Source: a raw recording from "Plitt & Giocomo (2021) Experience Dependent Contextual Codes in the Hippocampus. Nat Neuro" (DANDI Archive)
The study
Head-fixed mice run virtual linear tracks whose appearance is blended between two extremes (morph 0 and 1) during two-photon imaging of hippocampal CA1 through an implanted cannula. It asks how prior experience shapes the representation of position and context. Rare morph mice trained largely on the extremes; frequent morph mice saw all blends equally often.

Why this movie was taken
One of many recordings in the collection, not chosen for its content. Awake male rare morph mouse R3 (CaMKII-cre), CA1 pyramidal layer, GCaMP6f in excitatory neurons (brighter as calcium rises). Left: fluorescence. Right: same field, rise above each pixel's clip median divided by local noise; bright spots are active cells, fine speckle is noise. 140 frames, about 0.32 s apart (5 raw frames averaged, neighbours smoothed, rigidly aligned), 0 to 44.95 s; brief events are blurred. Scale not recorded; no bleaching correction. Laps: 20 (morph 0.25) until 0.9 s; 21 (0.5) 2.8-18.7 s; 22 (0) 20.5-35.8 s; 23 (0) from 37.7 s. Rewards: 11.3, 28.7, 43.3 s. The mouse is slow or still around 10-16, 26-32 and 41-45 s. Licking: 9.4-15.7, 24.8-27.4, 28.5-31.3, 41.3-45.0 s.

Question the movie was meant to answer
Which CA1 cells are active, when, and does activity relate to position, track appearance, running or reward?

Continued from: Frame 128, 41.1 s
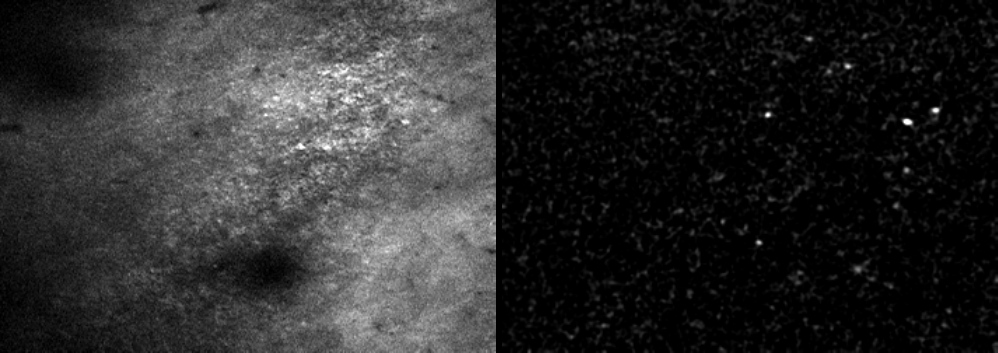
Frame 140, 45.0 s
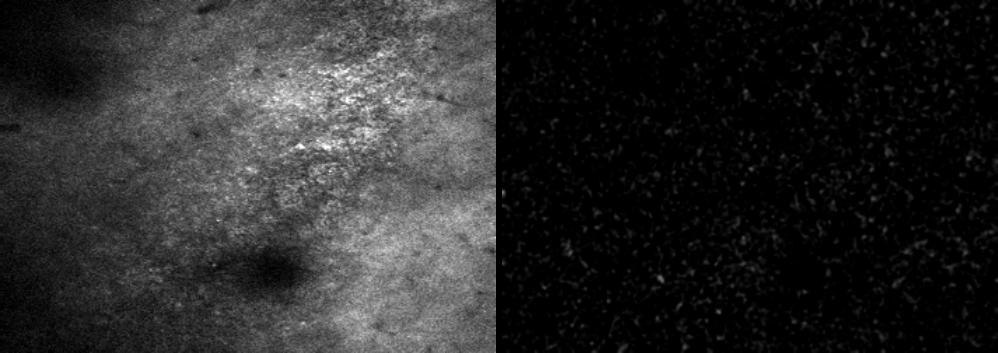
CA1 pyramidal activity shrinks to a few cells and then to no detectable source as the mouse slows and licks, the third such thinning near reward. The dense-end pair was gone or nearly gone by 41.7 s. A mid-layer cell already active before licking stayed bright through 42.7 s, weakened at 43.0-43.3 s and then vanished. The same cell fired on lap 22 at 24.6-24.9 s, near 235 cm; the mouse now stops near 240 cm, so it may be firing on because the animal has halted in or near its place field. A source in the smoother tissue flickered between strong and weak until 43.7 s.

A cell at the layer's margin was bright by 43.0 s, before the 43.3 s reward, so delivery is unlikely to have triggered it. It was brightest around 43.3-43.7 s, showed in raw fluorescence, and was gone by 45.0 s. No new ensemble followed reward, weakening my suggestion of reward-recruited cells.

Stopping remains the best shared explanation: the three halts fell near 345, 304 and 240 cm, yet each quietened the network. Baseline fluorescence has not declined, so bleaching does not explain the silence. Matching cells on laps 22 and 23 but not lap 21 point to remapping between contexts, though with only one lap at morph 0.5.

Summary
CA1 pyramidal cells integrate CA3 and entorhinal input under strong inhibition, so few fire at once; GCaMP6f reports mainly their bursts. Throughout the movie, small scattered ensembles replaced one another, most cells staying detectable for about a second. During lap 21, cells took overlapping turns, thinned around licking and reward, and left no clear source at 14.9 s. Activity returned at 15.8-18.8 s and continued between laps. Around ten cells switched on nearly together as lap 22 began (20.7-21.0 s), then gave way to staggered turns. The ensemble thinned before the 28.7 s reward, fell near silence at 31.0-31.7 s and recovered by 32.3-33.3 s. The end of lap 22 and the following gap (34.6-37.5 s) brought back the cells of 0-2.7 s, and lap 23 (38.2-41.1 s) retraced lap 22 cell by cell before a third thinning. Lap 21 used largely different cells.

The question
Largely yes, within a few laps. Running: active sources followed speed closely (rank correlation about 0.86 over 2 s bins), and the network quietened at halts near 345, 304 and 240 cm, so stopping rather than one place explains the silence. Position: about two thirds of lap 23's sources had fired over the same stretch of lap 22, in nearly identical order, although reward came at different places; distance and elapsed time cannot be separated, because speeds matched. Track appearance: the end of lap 20 (morph 0.25) and its gap matched lap 22 (morph 0), whereas lap 21 (0.5), run between them at similar speeds, overlapped at chance after its first second. That suggests remapping, with the 0.25 and 0 tracks sharing a map, but rests on one 0.5 lap. Reward and licking: neither triggered the thinning nor sustained firing; a few cells after reward (12.0, 29.4-30.1 s) remain ambiguous.

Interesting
1. Lap 21 began with about half of its few start cells shared with laps 22 and 23, then diverged within about a second. The network may start in a common state and settle on a map as scenery accumulates; hidden state inference models treat remapping as such a judgement about context (PMC7282808). The divergence is clear, its cause a guess. Many laps at each morph, with scene onset delayed, would test it.

2. Between-lap ensembles matched after laps 20 and 22 but not after lap 21, although the mouse ran fast in all three gaps. The map in use may outlast the track itself and reset only when the next lap appears. I am confident of the match, less so of its meaning. Longer gaps would show how long the trace persists.

3. The population fell almost silent while licking continued (14.9, 31.0, 45.0 s). Immobility may withdraw excitatory drive or strengthen inhibition; sparse spikes could be missed. Electrical recording, interneuron imaging and rewards given during running would separate these.

